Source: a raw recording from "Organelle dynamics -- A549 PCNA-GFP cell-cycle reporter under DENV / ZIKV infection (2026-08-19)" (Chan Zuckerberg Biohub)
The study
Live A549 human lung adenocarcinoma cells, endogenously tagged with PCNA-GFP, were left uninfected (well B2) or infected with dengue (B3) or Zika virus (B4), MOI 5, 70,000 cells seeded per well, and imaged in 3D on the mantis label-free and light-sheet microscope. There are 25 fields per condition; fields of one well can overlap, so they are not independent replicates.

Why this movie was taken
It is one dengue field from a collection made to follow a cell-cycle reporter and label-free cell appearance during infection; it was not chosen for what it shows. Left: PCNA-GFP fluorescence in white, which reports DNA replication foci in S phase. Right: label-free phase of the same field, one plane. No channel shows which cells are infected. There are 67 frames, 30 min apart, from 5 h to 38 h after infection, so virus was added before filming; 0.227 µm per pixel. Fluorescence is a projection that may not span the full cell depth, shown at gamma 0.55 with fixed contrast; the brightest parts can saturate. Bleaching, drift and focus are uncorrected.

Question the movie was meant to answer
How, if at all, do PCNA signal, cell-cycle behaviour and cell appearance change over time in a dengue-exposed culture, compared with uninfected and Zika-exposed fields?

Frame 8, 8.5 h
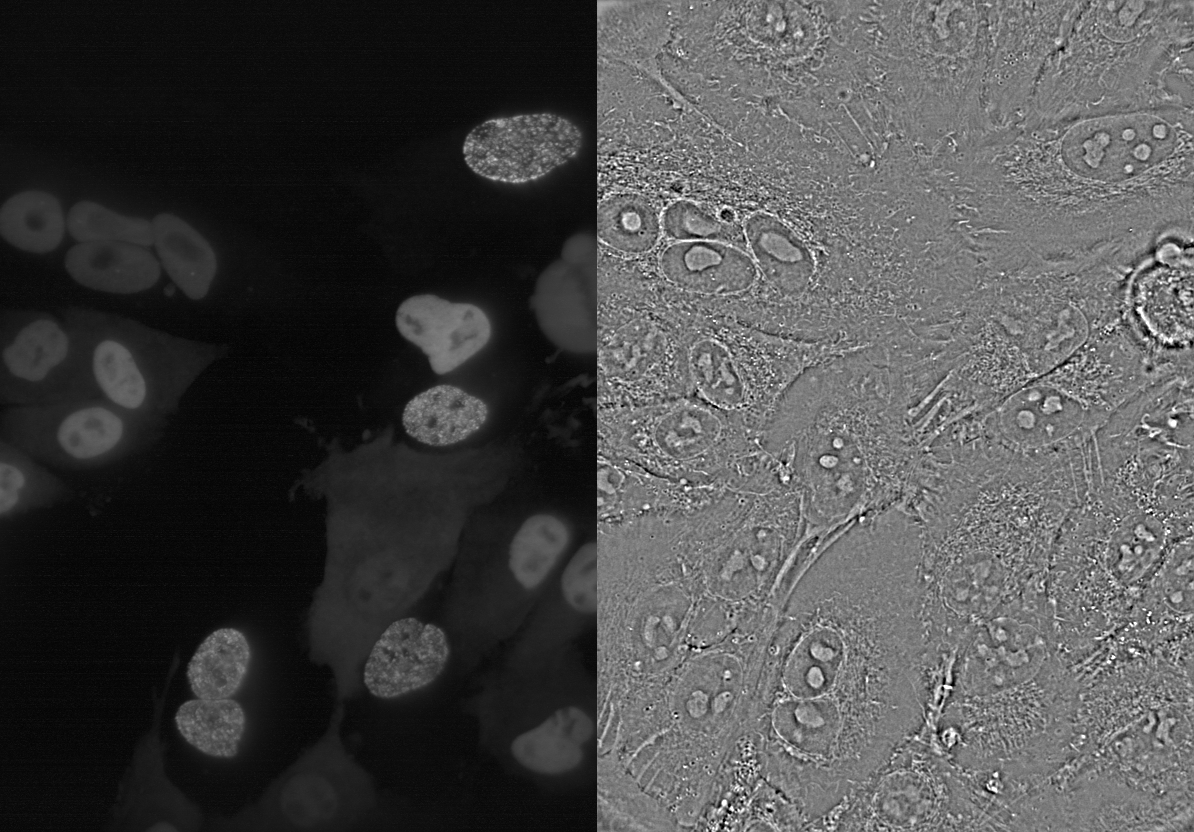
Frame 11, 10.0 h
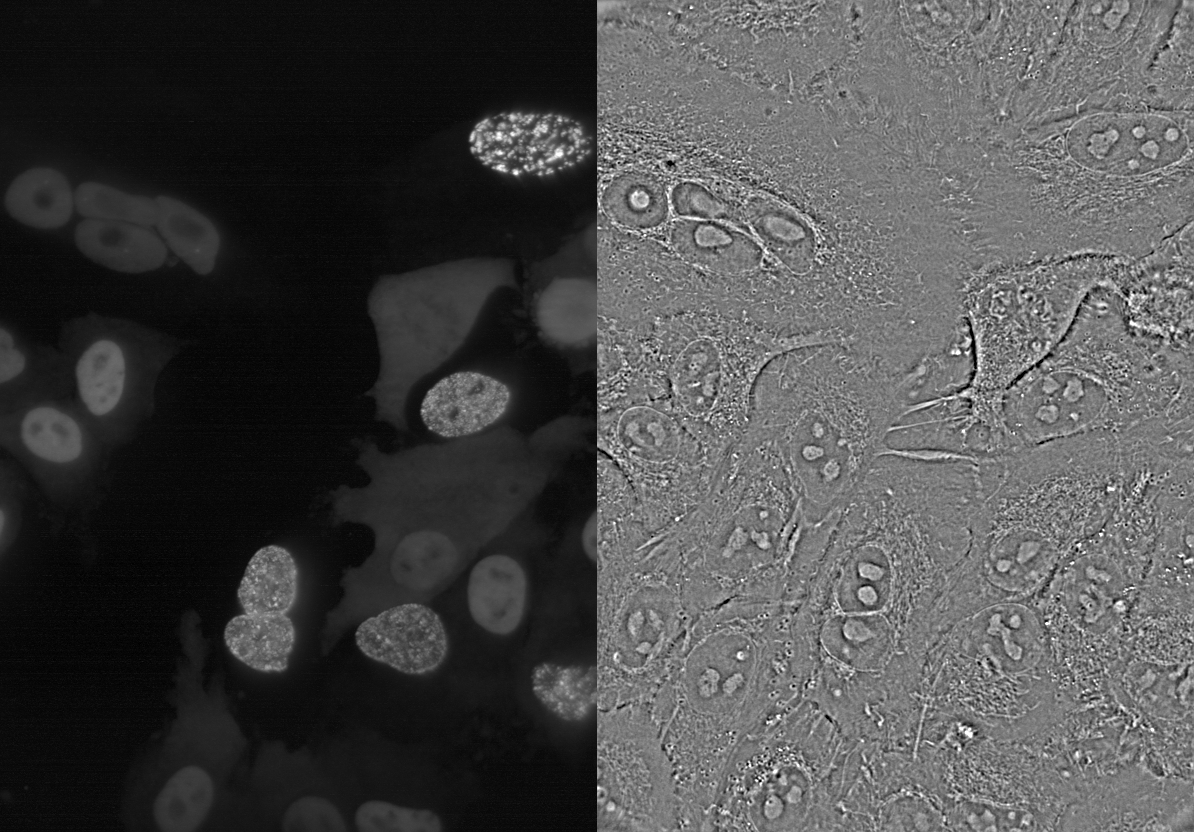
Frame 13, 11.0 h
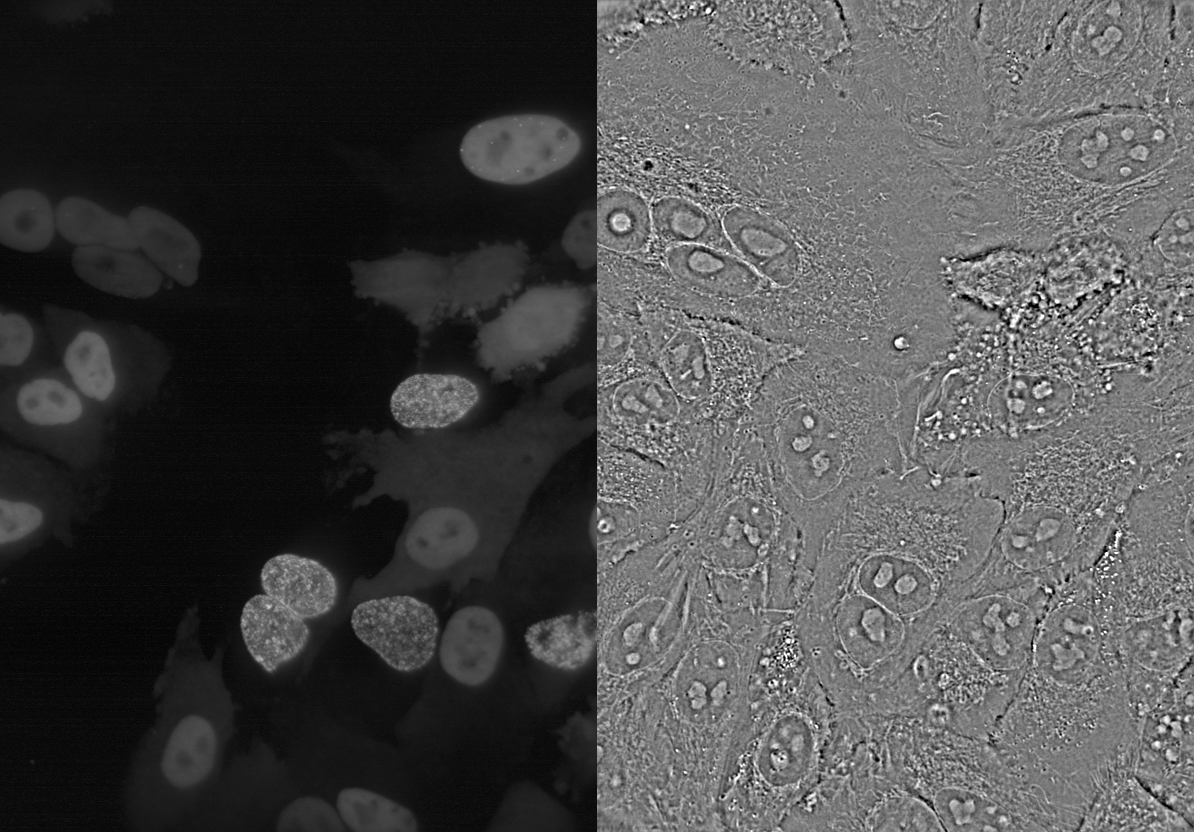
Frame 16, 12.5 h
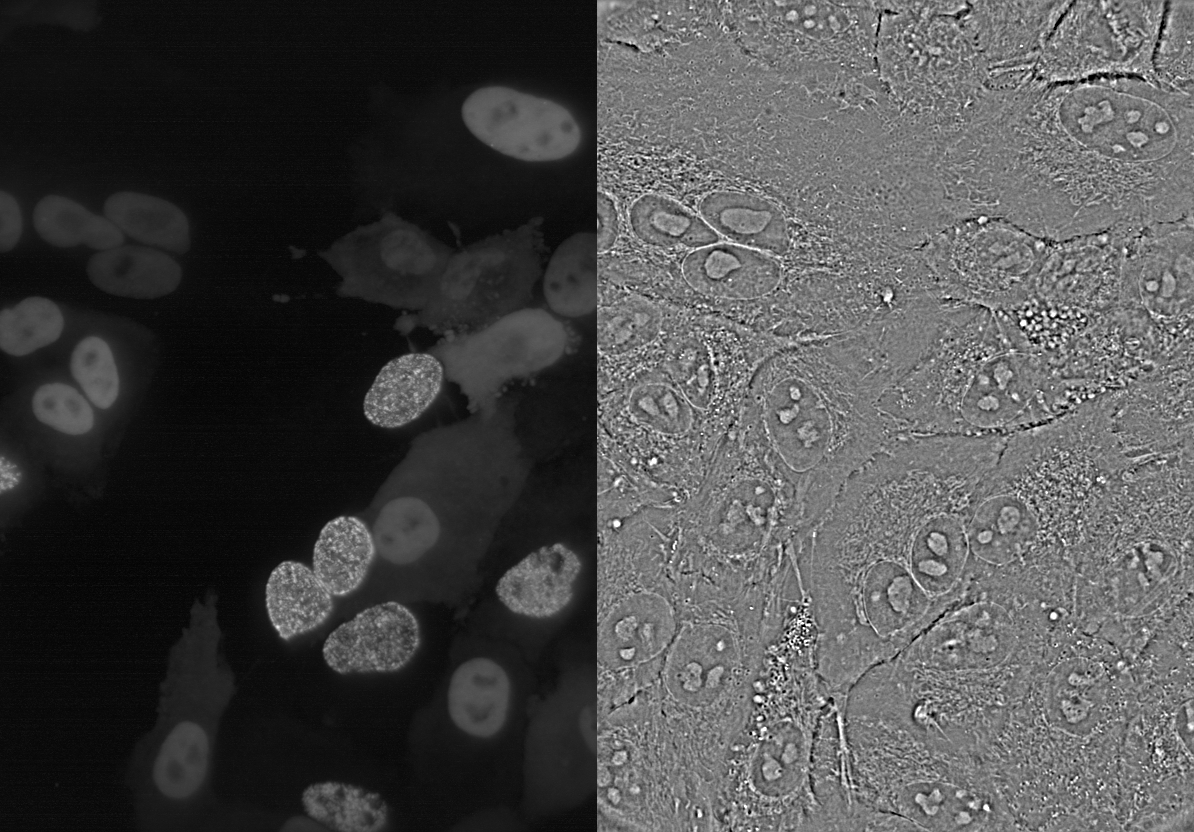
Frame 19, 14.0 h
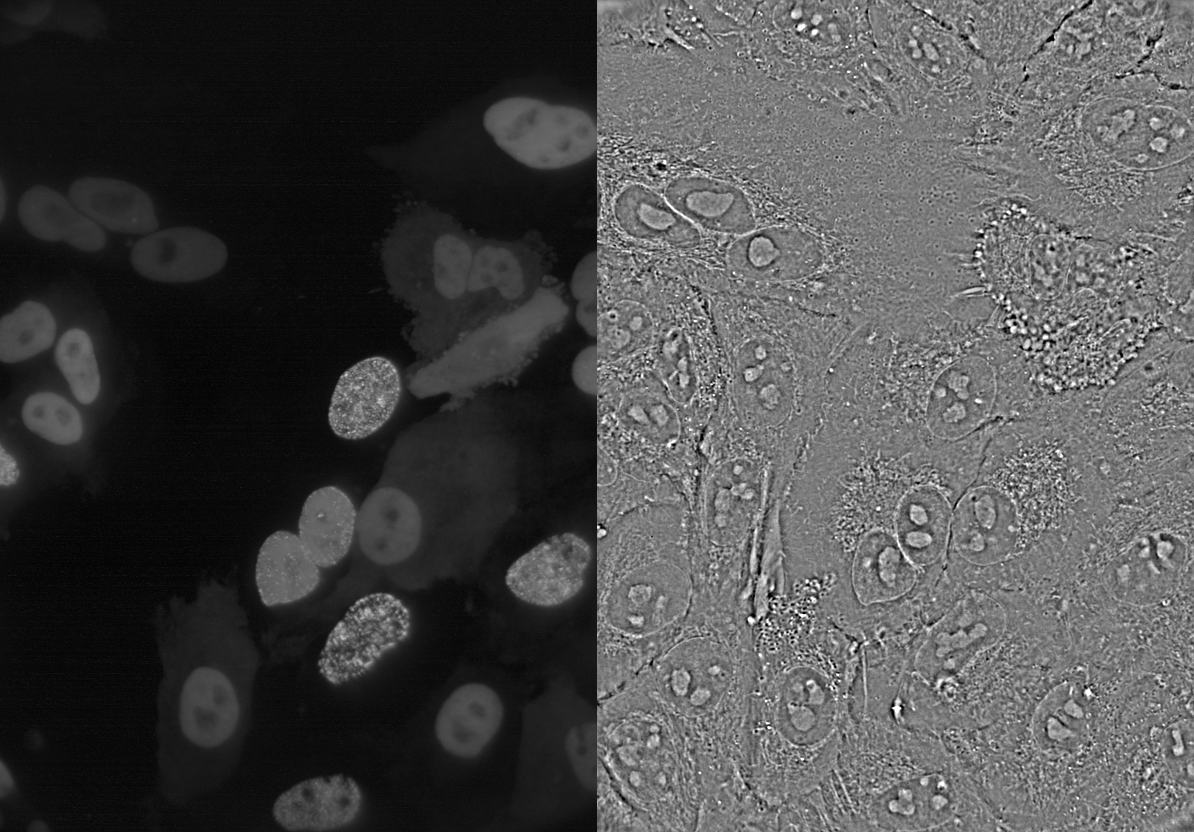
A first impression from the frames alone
Two mitoses each leave a spread, living body with whole-cell PCNA and no visible nucleus. Seen: after division both bodies spread, move and keep nearly even PCNA throughout. No PCNA-enriched nucleus appears in either, and phase shows none, whereas daughters born at 19.5 h recover nuclear PCNA within about 1 h. Established: cytoplasts without nuclei can stay alive and motile for a time. Inference: each received little or no chromatin, so there were two gross segregation or cleavage errors in one small field that also holds multinucleate and binucleate cells. An alternative is a nucleus present but unable to import PCNA and hidden in the single phase plane. A viral cause has no support here.

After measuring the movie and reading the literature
Some divisions leave one daughter without a nucleus
In three traced divisions of these lung cancer cells, two in dengue-exposed fields and one in an uninfected field, one daughter showed no nucleus while the other side showed two, and the best-followed empty daughter spread and moved for about 20 hours; with no DNA stain, absence of a nucleus is inferred.

The deciding tests, DNA or lamin signal, z-stacks and a count per mitosis, are not available in these files. What follows therefore shows bodies without a visible nucleus, not proven absence of DNA.

In mitosis PCNA-GFP spreads through the cell, and daughters normally gather it back into nuclei. In the main field the upper body's mother had a nucleus at 14.5 h and a metaphase plate at 15.0 h. At 15.5 h the cell had split with heavy blebbing; enriched nuclear signal lay on the right, where two nuclear profiles followed, and the left body was even. That body spread and moved for about 20 h, then blebbed. Its centre was dimmer than its rim in 5 of 6 frames measured (the sixth, frame 24, gave 1.20), and phase shows packed organelles there without an envelope or nucleoli.

The lower body looks similar, but its origin is cut by the field edge. So one, not two, of the reader's mitoses is confirmed, and neither body lasts to the final frame.

Some evidence weakens the case. A control division regained PCNA nuclei only after 1.5-2 h, and its ratio was near 1 at frames when phase showed nuclei. Uninfected daughters in B2_0135 stayed poor in nuclear PCNA for hours. My uniformity measure overlaps that of real nuclei, phase texture did not discriminate, and tracking leaked. The reading rests on following the division, visible phase structure and the other side's nuclei together.

The pattern recurs in two of five other movies: uninfected B2_0053, where two anaphase bars are seen, and dengue B3_0078. In all, 3 of 3 traced events show two nuclear profiles opposite the empty body; anaphase is seen in one. This favours cleavage to one side of both chromosome sets, but furrow and spindle were not imaged. The uninfected case shows that virus is not required. I counted no mitoses, so rates are unknown; no case was recognised in the other uninfected field or the single Zika field.

Processing could contribute: the fluorescence projection may miss part of the depth, the gamma and contrast are fixed, phase is one plane, and 30-minute sampling skips anaphase in the main event. A fixed artefact is unlikely, since nearby nuclei remain visible and the bodies move, but a nucleus out of plane is not excluded.

The nearest paper opened, PMC5691081, reports misplaced furrows and binucleate cells after anillin-DIAPH3 disruption. What remains new is modest: unprompted examples with the empty daughter followed for hours.

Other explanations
1. Nucleus present but slow or unable to import PCNA. For: real in this dataset (control division 1.5-2 h; B2_0135 for hours), and a nucleus can be missed by PCNA ratio. Against: those nuclei show in phase; none seen in the upper body in about 20 h, and its dim centre carries organelle texture. About 12%.
2. Nucleus outside the phase plane or projection depth. For: one plane, projection depth unknown. Against: spread cell with organelles in focus and neighbouring nuclei visible; nuclear signal on the other side at frame 22. About 8%.
3. Small micronucleus: not excluded; compatible with the main account.
4. All unsegregated chromosomes going to one daughter. Against: two bars in B2_0053 and two nuclei in B3_0078. For the main event anaphase falls between frames. About 20%.
5. Dengue needed: against, one uninfected case. Dengue changing the rate: untested.
6. Light exposure or an error-prone lineage: not separable; all wells were illuminated.
7. Debris or a dying cell: against, long spreading and movement before terminal blebbing.

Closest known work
Nearest opened: PMC5691081 (passages only). Disturbing anillin-DIAPH3 in human cells gives disorganised, mispositioned furrows and many binucleate cells (79.6% after anillin depletion, 4.0% in wild type). Same: misplaced furrow, binucleate outcome. Differs: depletion, and the passages shown do not mention an anucleate daughter. Left as new: unprompted examples in A549 with the empty daughter followed for hours.
PMC6784142 (opened for terms): only the cited title of Sedzinski 2011 on polar contractility and furrow position was seen; that paper was not opened.
PMC5438690 (opened): failed mitosis and binucleate cells in spheroids; no match for anucleate, enucleat or cytoplast.
PMC7500557, PMC12341899 (abstracts only): nucleus-free cells made by enucleation and their mechanics or locomotion; not produced by division.
PMC544570, PMC1853238 (abstracts only): midzone and Plk1 in cytokinesis; related, different.

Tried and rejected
- Maximum/median PCNA as proof of no nucleus: overlaps the control's real nuclei, rejected.
- Phase SD in small circles: does not discriminate, so the phase evidence is visual only.
- Region tracking: outlines include neighbours; B3_0078 failed, B2_0053 jumped. Areas, totals and PCNA stability not used.
- Hand ROIs: frame 24 centre/rim 1.20 and control frame 12 ratio 1.03 go against the expected direction; likely placement errors, reported and not removed.
- B2_0135 after frame 51: empty-looking in PCNA, nuclei in phase; rejected as a case.
- B3_0025 frames 39-65 and the right cluster of B3_0078: ambiguous, not counted.
- Literature: four searches on the mechanism or spontaneous cases and one on anillin did not return a matching spontaneous case; open papers only.

